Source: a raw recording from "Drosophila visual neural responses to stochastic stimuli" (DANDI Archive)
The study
The authors alter ion channel expression in single cell types of the fly motion-detection circuit and ask how input timing sets speed tuning. T4 (light edges) and T5 (dark edges) are direction-selective; T4 is excited by Mi1 and Tm3 and inhibited by Mi4 and CT1.

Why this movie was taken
It is one of many recordings across genotypes, not chosen for what it shows, and may be uneventful. A living female fly overexpresses the potassium channel slowpoke in Tm3; two-photon imaging (930 nm) shows T4 and T5 in the optic lobe with GCaMP6f, brighter when calcium rises. Left: fluorescence. Right: dF/F against each pixel's 25th percentile in this clip, from -100% (black) to +707.7% (white). The clip covers 0-59.69 s of a longer recording: 195 frames, each averaging 4 raw frames, about 0.31 s apart if the stated 13 Hz is right (a header says 3 Hz). Visual stimuli were used in the session, but what was shown and when is not stored. Horizontal stripes or uniform flicker are probably stray stimulus light. Frames appear already motion-corrected; 131 raw frames were shifted back, leaving black margins and possible jumps. Scale not recorded; the view may be rotated or mirrored.

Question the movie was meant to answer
How does calcium in T4 and T5 vary over time and place during a visual session when Tm3 overexpresses slowpoke?

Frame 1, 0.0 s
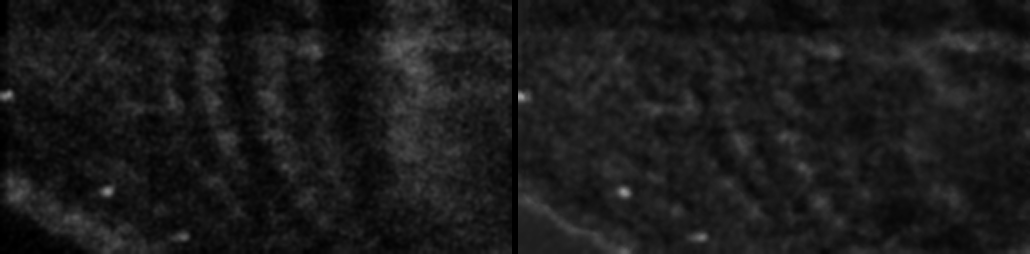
T4 and T5 neurons are where the fly's visual system first signals motion direction strongly. T4 dendrites in medulla layer 10 compare inputs from neighbouring points in space, with Mi1 and Tm3 exciting and Mi4 and CT1 inhibiting. T5 does the equivalent for dark edges in the lobula. Both send axons to the lobula plate, where, from other work, four layers each receive terminals tuned to one of four directions. The curved, parallel bands here are probably terminals in some of those layers, and the broader diffuse zone beside them may be dendritic neuropil, though the orientation is unknown.

Slowpoke is a calcium-activated potassium channel. Extra slowpoke in Tm3 should speed its repolarisation and alter the timing or size of the excitation reaching T4; T5 should be affected less directly, if at all. GCaMP6f will report the result as calcium in T4 and T5 together, so this view alone cannot separate them.

For now the population looks quiet. The bands are visible mainly through resting indicator fluorescence, and dF/F is near baseline with only faint structure along them. A few compact spots are well above their own baseline, possibly calcium in single processes, but one frame cannot exclude tissue shift. No layer is selectively active.

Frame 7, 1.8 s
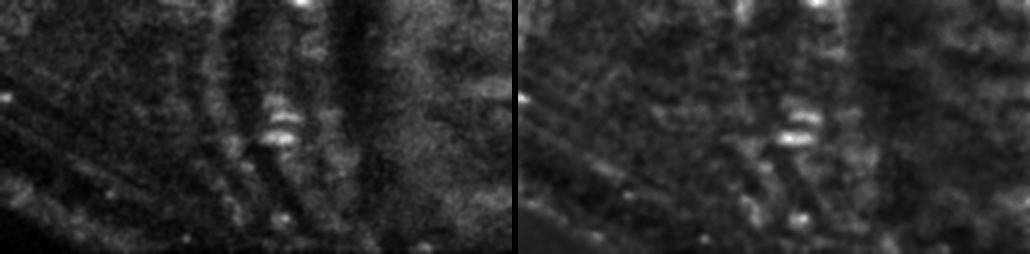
A few T4/T5 terminals are now raising their calcium, mainly within one layer of the lobula plate (if the bands are those layers). Two neighbouring short segments across the middle band start to brighten by about 0.9 s and keep climbing in place to 1.8 s, joined by a spot farther down and another at the band's upper end; the flanking bands rise more weakly.

Terminals are arranged retinotopically, so such discrete patches suggest that a few points in visual space are driving cells, with one direction favoured. GCaMP6f can rise faster than this roughly one-second climb, so the drive is probably sustained or repeated, though the stimulus is unknown and slowpoke's effect cannot be read without controls.

The focal plane also drifts: oblique fibres appear beside the bands while two of the earlier compact spots fade, so those spots were more likely structures leaving the plane than calcium. Drift could contribute to the patches too.

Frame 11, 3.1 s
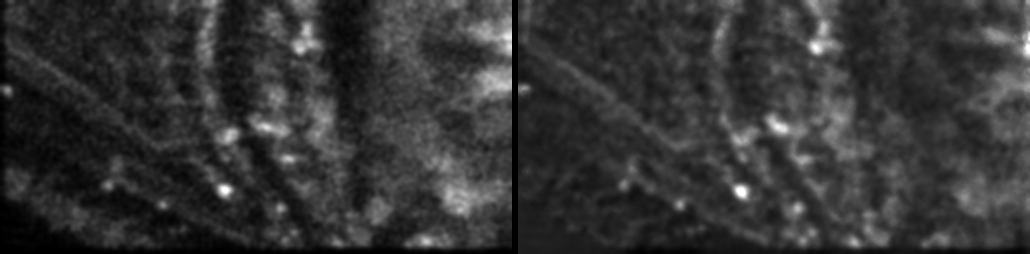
T4/T5 terminals in the middle band probably stay active as calcium signal appears in other layers. The two neighbouring segments that lit up first lose their shape, one largely gone by 2.2 s and the other reduced to an irregular patch, yet fluorescence averaged over their site barely changes from 1.8 to 3.1 s and its brightest part loses only about a tenth after 2.2 s. The changing shape is therefore at least partly a different section through the same terminals, and a fall in drive to those retinotopic points is not shown.

Meanwhile the outer curved band brightens along its length, the band nearest the dark gap gains a spot that doubles in brightness by 3.1 s, and patches of the presumed dendritic neuropil rise. This weakens my earlier suggestion that one direction was favoured: several layers now carry signal, as flicker, changing motion or spontaneous activity might produce.

The plane is still drifting, however. A long, bent fibre sharpens beside the bands, and the compact spot growing near their lower end since 2.2 s may be a process entering focus. Some of the apparent spread may therefore be anatomy.

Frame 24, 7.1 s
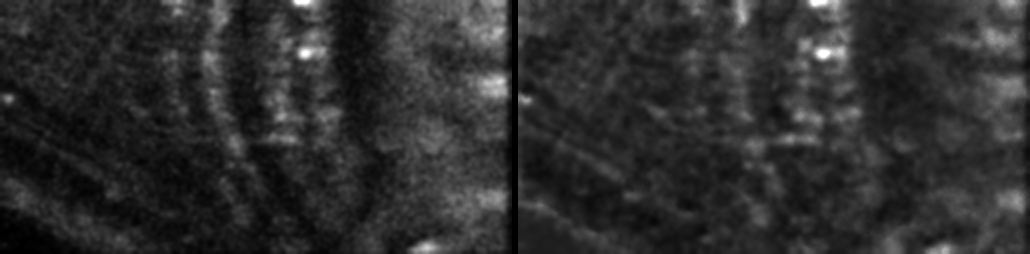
The brain is probably shifting back and forth in depth, so the T4/T5 terminals are being sampled in two alternating views. One, centred near 3.4, 4.9 and 6.3 s, shows a smooth outer band and, at first, a compact spot near the lower end of the bands. The other resolves short, regularly spaced rungs crossing the middle bands, probably terminals or axon segments of neighbouring retinotopic columns. The alternation repeats about every 1.5 s, so a rhythmic movement of the fly, such as muscle contraction in the head or body, is a likely cause.

The clearest candidate for calcium is the spot in the band nearest the dark gap. It stays far above baseline in both views, suggesting sustained activity in one or a few terminals. Within matching views, the slanted middle-band segment and the lower spot fade by 6.5 s, consistent with falling calcium, though depth may not match exactly. The rungs grow more distinct by 5.8 s and persist at 7.1 s.

My earlier account of drift was too simple: some of the apparent spread between layers at 3.1 s may reflect this alternation. Its rhythm belongs to the tissue, and no stimulus-locked rhythm in the terminals can be inferred from it.

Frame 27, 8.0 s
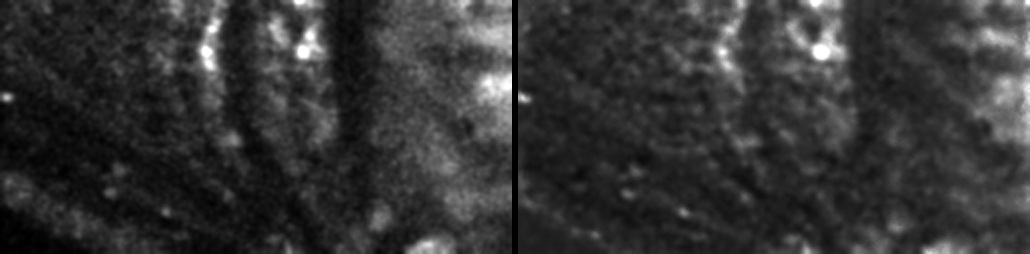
T4/T5 calcium is probably rising locally in the outer band: a short stretch near its upper end starts to brighten at 7.4 s and becomes a strong beaded segment by 8.0 s, about twice its level at 7.1 s and half as bright again as in the more similar view at 6.5 s. The same band farther down stays level, so the rise is confined to a few terminals. The persistent spot beside the dark gap stays high, and terminals just around it strengthen too. Both sites lie at about the same level along the bands. If the earlier rungs mark columns crossing the layers, neighbouring points in visual space may be driving two layers together, as flicker or changing motion could, but the stimulus is unknown.

Depth is changing as well: single thin processes cross the bands only at 7.4 s, the rungs dissolve by 8.0 s, and the oblique fibre gives way to isolated spots. The outer-band rise therefore needs confirming when this plane returns. Large patches in the presumed dendritic neuropil also brighten, but they lie against the shifting margin, where dF/F is least reliable.

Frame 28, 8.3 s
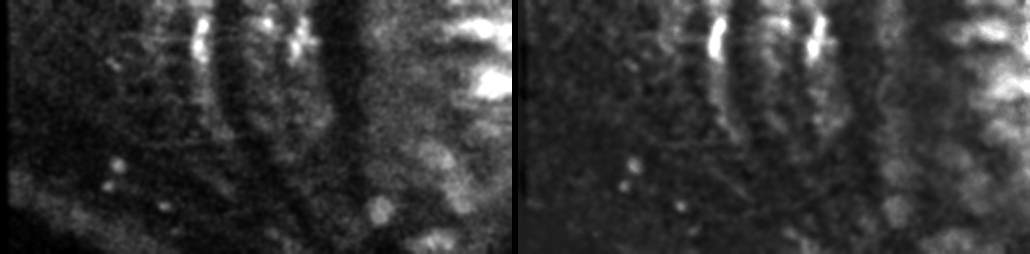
The T4/T5 terminals in the outer band probably do carry a strong, local calcium rise. The smooth outline of this band returns along much of its length, yet only the stretch near its upper end is far above baseline, now as a solid segment rather than beads. Refocusing alone should have lifted the band more evenly, so this supports the rise I had left unconfirmed, although the shift in depth may still exaggerate its size.

At the same level, signal in the band nearest the dark gap changes from a round spot to an elongated segment, so this view probably catches a longer part of the same terminals or their neighbours. Terminals between these two bands are weaker and patchy. Two presumed direction layers therefore remain active at similar retinotopic positions, but a shared stimulus is only a guess.

The presumed dendritic neuropil also brightens, but its edge rises as a strip along the dark gap, which suggests tissue movement there.

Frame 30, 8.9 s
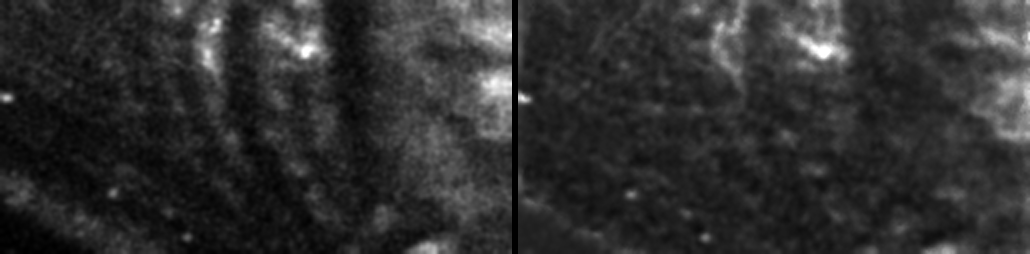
T4/T5 terminals in the outer band may be starting to lose calcium, while those beside the dark gap stay active. From 8.3 to 8.6 s the plane barely moves, since the isolated spots and rounded bodies below the bands keep their places and shapes. Over that step the brightest part of the outer segment drops by about 15%, and the fainter stretch below it fades. A drop of this size within about 0.3 s is plausible for GCaMP6f once drive weakens, although a small depth change could also produce it. The terminals by the gap hold their signal, so the two presumed direction layers separate only slightly, too little to show that they receive different drive.

By 8.9 s the brain has shifted again: those rounded bodies fade or vanish, and the outer segment becomes a thin, branched outline. Its further loss cannot be credited to calcium. The site by the gap remains strong but now continues obliquely into the middle band, possibly neighbouring terminals or an axon crossing layers.

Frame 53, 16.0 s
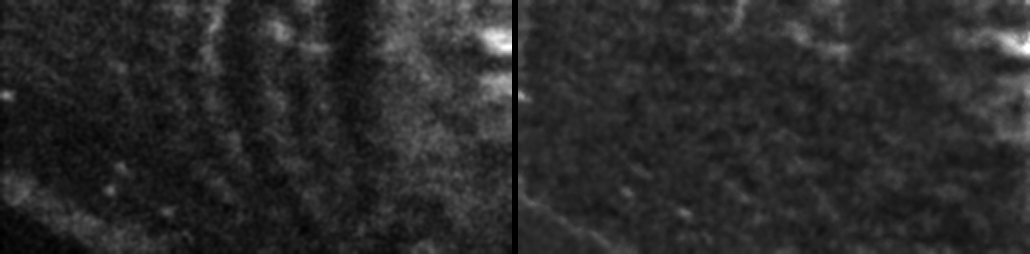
T4/T5 terminals are probably returning toward rest, with one further shared calcium rise on the way. From 9.2 to 10.2 s the upper outer-band segment and the terminals by the dark gap lose nearly half of their signal together, so the small separation at 8.6 s did not develop. The brain still alternates between two depths, so only matching views can be compared. In the view at 8.9 s, the site by the gap was strong; it is far weaker when that view returns at 11.4 s and stays low at 16.0 s.

In the other view, both sites are moderately active at 10.2 s and clearly stronger at 13.5 s, then both are weak by 14.8 s. The small bodies below the bands match well between 10.2 and 13.5 s, which supports calcium, but thin outlines along every band show that displacement contributes.

Stray light outside the tissue climbs several-fold between about 7 and 13.5 s and then stays high; recordings of other flies share this climb, so it probably comes from the stimulus display. The strongest terminal activity falls during this brightening and wanes once the light is steady, as expected if changing or moving edges drive these cells, although one rise cannot prove it. Lower terminals stay near baseline.

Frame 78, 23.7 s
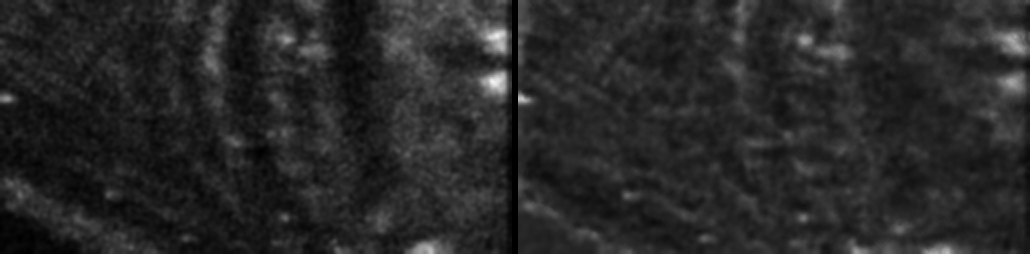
T4/T5 terminals beside the dark gap probably have a brief calcium rise of their own, within a mostly quiet period. At 18.5 s two adjoining clusters, one in the middle band and one nearer the gap, brighten well above their level at 17.2 s, then weaken by 19.7 s and are near baseline by 21.2 s, comparing returns of the same view. The small bodies below the bands barely move from 17.2 to 19.7 s, which favours calcium. The outer band changes little, so the two presumed direction layers need not rise together. By 23.7 s both sites are brighter again, but rungs and oblique fibres show that the plane has shifted, so this second rise is less certain.

Signal at the lower ends of the bands, and in a rounded body beside them, grows from 21.5 s to a burst at 22.5 s and is weaker in the view at 23.7 s. Landmarks elsewhere match between 19.4 and 22.8 s, while this body more than doubles, so calcium may contribute beside the movement that brings in new fibres. Stray stimulus light is falling by then. Patches at the far edge of the presumed dendritic neuropil have been bright since about 3 s; they dip and partly recover after 18.5 s, which the shifting margin leaves unexplained.

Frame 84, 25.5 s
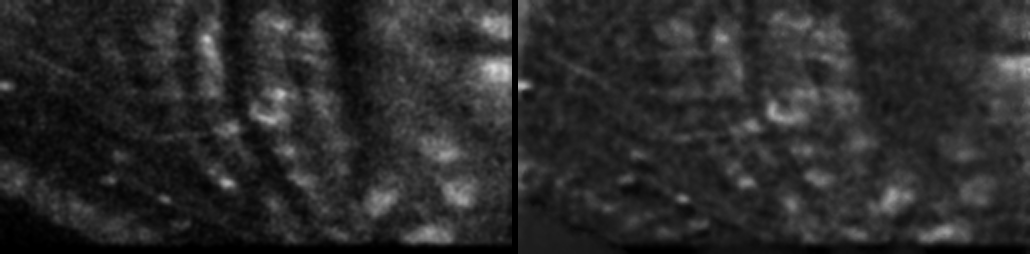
A new group of T4/T5 terminals is probably raising its calcium, farther down the middle band than the upper clusters. The brain is moving in depth within a second, but the 24.6 and 24.9 s views resemble 23.7 s: the two upper terminal clusters return in nearly the same places, while an irregular patch now stands lower in the middle band where signal was near baseline. A similar comparison holds in the other view, where this site nearly doubles between 22.8 and 24.3 s and by 25.5 s has become a bright curved segment. That shape is probably several adjoining boutons.

If position along the band is retinotopic, drive has reached another point in visual space. Part of the outer band also strengthens by 24.9 s, so more than one presumed direction layer may be involved. The rise comes as stray stimulus light falls back to its low level, so a dark edge acting through T5 is one possible drive, but the pattern shown is unknown.

Two rounded bodies at the lower ends nearly double over the same matched views, from 22.8 to 24.3 s. They may be cell bodies whose calcium rises with the terminals, although depth change still contributes to their sharpness at 25.5 s.

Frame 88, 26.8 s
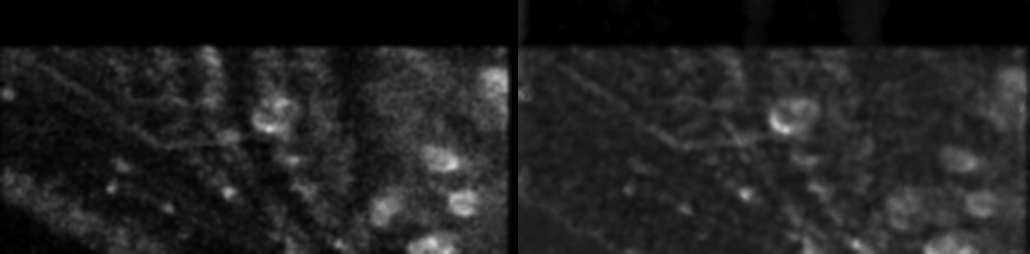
The T4/T5 terminals low in the middle band remain active, with calcium that is probably sustained. One side of this site peaks at 25.8 s, weakens by 26.5 s and partly recovers at 26.8 s, but fluorescence averaged over the site in similar views stays within about 5% across those three times. The apparent flicker is therefore mostly the changing section through the arbor. The site's steadiness through these shifts favours raised calcium over a single refocusing event.

The site now resolves as a ring around a dim centre, probably boutons or branches wrapped around an unlabelled profile, which supports a local arbor more than a uniform stretch of layer. The long bent fibre also sharpens toward it; it may be the supplying axon, but contact is not resolved.

The persistent patch at the far edge looks compact and rounded at 26.8 s, much like the hollow bodies below it, so it may be a cell body rather than active dendrites. If so, part of the diffuse zone is cell-body rind and not dendritic neuropil. The rounded bodies stay bright together with the terminals. Upper terminals now fall partly outside the usable area, so their apparent quiet is uninformative.

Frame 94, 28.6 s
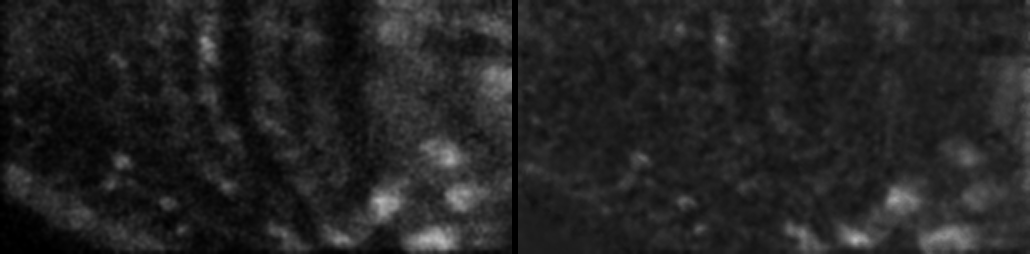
T4/T5 terminals low in the middle band are probably falling back toward rest. The ring narrows to a crescent by 27.1 s and is replaced at 27.4 s by a chain of short segments along the same band, then this site fades step by step to near baseline at 28.6 s. By 28.0 s the small bodies below roughly match their 26.8 s arrangement, yet only a faint arc remains at the ring's site, which favours a real calcium loss. The bent fibre has not returned, however, so the depths are not identical.

The burst at 27.4 s spans several bands, isolated spots and at least one rounded cell-like body. Full-field drive could raise many cells together, but with the view changing in the same step, displacement is likelier to explain much of it.

The upper terminals are back in the usable area by 28.3 s and, apart from one modest segment at 28.6 s, lie near baseline. Most of the visible T4/T5 population is therefore quiet.

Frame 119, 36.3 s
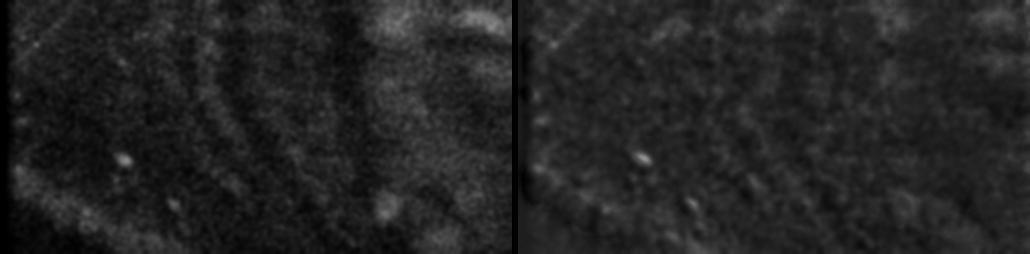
T4/T5 terminals are mostly at rest, with one brief calcium rise. The upper segment that was modestly active at 28.6 s fades by 31.1 s, about doubles by 32.3-32.6 s, and is almost back to baseline at 33.8 s. The bodies below the bands match well between 31.1 and 32.6 s, so calcium is likelier than refocusing. Terminals at the same level in adjacent bands rise only faintly, so drive probably reached one retinotopic position and mainly one presumed direction layer. Terminals farther down stay quiet. Stray stimulus light starts to climb again from about 31.5 s, so an edge or pattern entering this part of the visual field could be the cause.

The rounded bodies fade to about half between 28.6 and 34.8 s in views where other landmarks still match, and the uppermost is lost by 33.8 s. Slowly falling calcium in cell bodies and slow depth drift both fit, and this view alone cannot decide. The uppermost resolves a dim centre at 32.6 s, consistent with a T4/T5 cell body whose nucleus excludes GCaMP6f. By 36.3 s the compact spots outside the bands brighten as an oblique fibre appears, so they are probably processes entering the plane.

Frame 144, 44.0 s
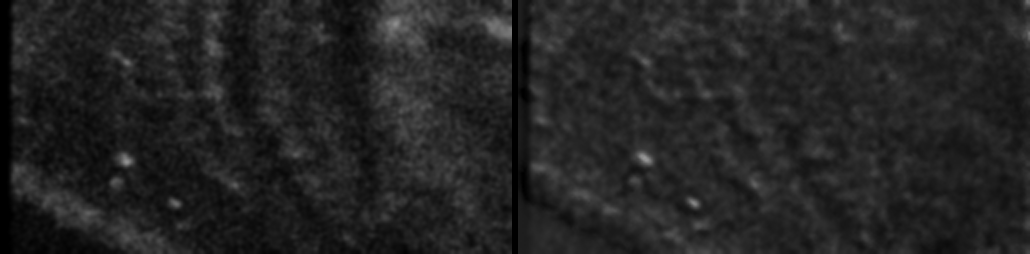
T4/T5 terminals stay at rest across this interval: no stretch of any presumed direction layer rises clearly above its own baseline, and the presumed dendritic neuropil stays even. The bands remain traceable by resting indicator fluorescence, so their terminals are still in view, and they are quiet at both depths. Stray stimulus light is high and steady for most of this time, about 36-43 s, much as during the earlier quiet spell around 14-20 s. T4 and T5 respond to moving edges more than to steady light, so a bright but unchanging scene could explain the silence, which need not reflect slowpoke in Tm3.

What changes is mainly depth. Of two adjacent compact spots outside the bands, one brightens as its neighbour fades and the order then reverses, again and again about every 1.5 s, as expected of thin processes carried through focus by the same rhythmic movement as before. The rounded, probable cell body fades gradually and is still faintly visible near 39 s, so slow drift or a slow fall of its calcium continues too. By 44.0 s a fine process reaching the outer band sharpens; its faint signal is probably also refocusing rather than calcium.

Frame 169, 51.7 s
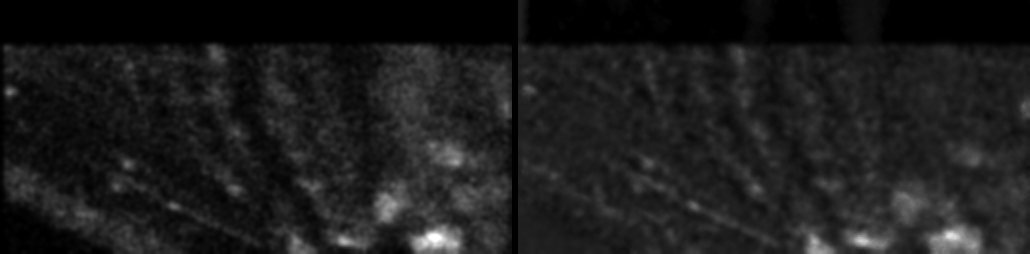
T4/T5 terminals break their silence with one calcium rise of about two seconds shared across several bands. They are quiet until 46.5 s. The signal begins by 46.8 s and is strongest from 47.4 to 48.0 s, when a long stretch of the outer band, the fainter band beyond it, and clumps in the middle band and beside the dark gap are well above baseline. The compact spots outside the bands lie nearly where they did at 45.2 s, when these terminals were quiet, so calcium is the likelier cause, although rounded bodies emerging by 48.0 s show some depth change. Activity in several presumed direction layers fits incoherent local motion, which should spread T4/T5 activity across layers (PMC9651947), but spontaneous activity is possible. The rise falls while stray stimulus light is dropping, as the one low in the middle band did at 24-27 s. By 49.2 s mainly one spot stands out, and by 50.5 s the bands are near baseline.

The uppermost terminals are then lost in a margin left by image alignment. Rounded bodies sharpen beside the lower ends, and the one nearest the bands goes on brightening after the terminals fall quiet. Focus could do this, but so could calcium that outlasts the terminal signal in a cell body. A thin fibre now runs through the compact spots, supporting the view that they are stretches of processes crossing the plane.

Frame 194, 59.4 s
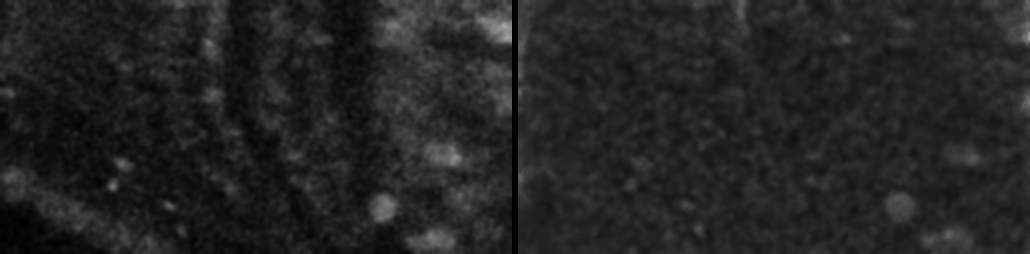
T4/T5 terminals are mostly at rest but have one more local calcium rise before the clip ends. At 52.9 s, a beaded chain along the outer band stands modestly above baseline, with fainter segments in its neighbours. It is nearly gone by 54.2 s, but thin outlines and the breaking-up of the oblique fibre show a depth change, so calcium is uncertain.

The uppermost terminals return to the usable area at 56.3 s. A short upper segment of the outer band then more than doubles by 57.2 s, and a patch low in the middle band, near the site active at 24-27 and 47-48 s, rises by about half. The patch is gone by 58.2 s and the segment weakens, with a partial recovery at 58.8 s. At 59.4 s, in a view resembling 56.9 s, it is much dimmer, which favours calcium over refocusing. Stray stimulus light begins to climb again at about 56 s, as it did before the single-segment rise at 32.6 s.

The probable cell body near the bands fades by about half between 52.0 and 58.2 s in views where other landmarks match, and resolves as a smooth disc while the terminals are quiet. Its brightness may combine focus with slowly falling calcium. The clip's rises are local and brief, but without the stimulus pattern or matched controls they do not reveal slowpoke's effect.

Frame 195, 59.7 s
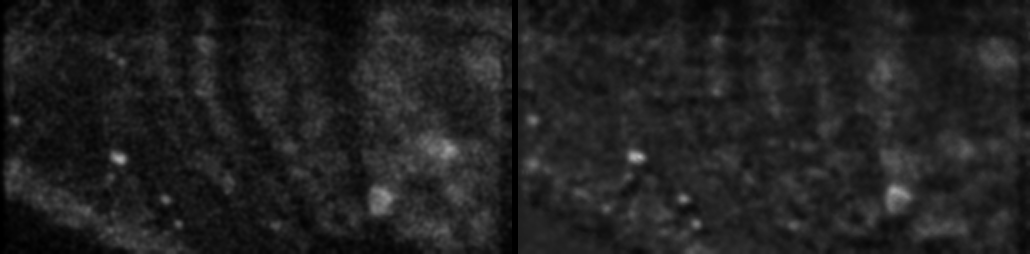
The rhythmic shift of the brain carries the view over once more as the clip ends, so T4/T5 terminals are probably still near rest rather than starting a new response. Within about 0.3 s, faint dF/F segments appear at the same level in several presumed direction layers, and the near edge of the presumed dendritic neuropil rises as a strip. On its own this could be weak drive reaching several layers, but fluorescence in the bands themselves does not rise over this step. The whole scene also resembles the view at 58.2 s, one turn of the roughly 1.5 s alternation earlier, more than it does 59.4 s. One of the two adjacent compact spots strengthens sharply while its partner is lost, and the far patch of neuropil is replaced by a rounder one lower down, as expected of movement in depth.

The probable cell body turns from a smooth disc into a smaller, angular shape with an uneven interior, much as at 58.2 s, so this is probably a different section through it, or a neighbouring body. Calcium in the terminals therefore shows no clear change at the end, although stray stimulus light is still climbing.

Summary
T4 and T5 dendrites compare inputs from neighbouring points in space and signal motion direction, T4 for light edges and T5 for dark. Their axons end in the lobula plate, where other work places terminals for four directions in separate layers (PMC5997761). The curved bands are probably those terminals.

Terminals began near rest, then a few raised calcium locally: in the middle band from 0.9 s to about 6 s, and in the outer band and beside the dark gap most strongly at 8.0-9.2 s. Both of the latter sites rose again around 13.5 s. Further rises came beside the gap and in the middle band at 18.5 s, low in the middle band at 24-27 s, in one upper segment at 32.6 s, across several bands at 46.8-48.6 s, and in the outer and middle bands at 56.6-57.8 s. Most later rises lasted one to a few seconds. Terminals were quiet from about 36 to 46.5 s. The view moved in depth about every 1.5 s throughout, bringing fibres and probable cell bodies in and out of focus.

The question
The movie answers partly. Calcium in T4/T5 terminals varied as sparse, local rises, sometimes at the same level in two or more presumed layers, against long quiet periods, and later rises were mostly weaker than the first. The best evidence comes from similar views or from changes in fluorescence that displacement cannot explain: 8.0-8.6, 10.2-13.5, 17.2-19.7, 22.8-28.6, 31.1-32.6, 45.2-48.0 and 56.9-59.4 s. Steps such as 27.4 and 59.7 s mainly reflect displacement. Calcium in dendrites is unresolved, since margins shift and part of the diffuse zone holds probable cell bodies. T4 cannot be separated from T5, and layer identity is inferred.

Stimulus timing is partly visible: stray light outside the tissue repeats about every 24 s (dim near 4-7, 25-31 and 50-56 s; bright and steady near 13-20 and 36-43 s) on the same schedule in five other flies. The longest silence falls mostly in steady bright light, and several rises fall while light is changing, but over so few cycles this link is not statistically secure. Local bursts also occur in other genotypes, including a genetic control, so the movie shows nothing specific about slowpoke's effect or speed tuning.

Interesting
1. Terminals at one level rose together in separate bands (8.0, 13.5, 47.5 s), but mainly in one band at 32.6 s. Coherent motion should concentrate T4/T5 activity in one layer and incoherent motion should spread it (PMC9651947), so the stimulus may have changed between these times. Confidence is moderate for the joint rises and low for the cause. Test: map receptive fields with known stimuli, imaging T4 and T5 separately.

2. The low middle-band site was active in the first seconds, at 24-27 s and at 47-48 s, about 22 s apart later on, close to the light cycle. Its rises may be repeated responses that weaken by adaptation, or slow drift may reduce them; confidence is low. Test: average many light cycles against the stimulus record, with darkness as a control.

3. Rounded, probable cell bodies brightened around the terminal episodes near 3, 25 and 48 s and faded over several seconds or more, even in views where other landmarks matched. Calcium in cell bodies may outlast the terminal signal, but depth can mimic this; confidence is low. The 1.5 s movement persisted through active and quiet periods alike, so it does not by itself explain the activity. Test: co-express a calcium-insensitive red marker, image volumes and film the fly.

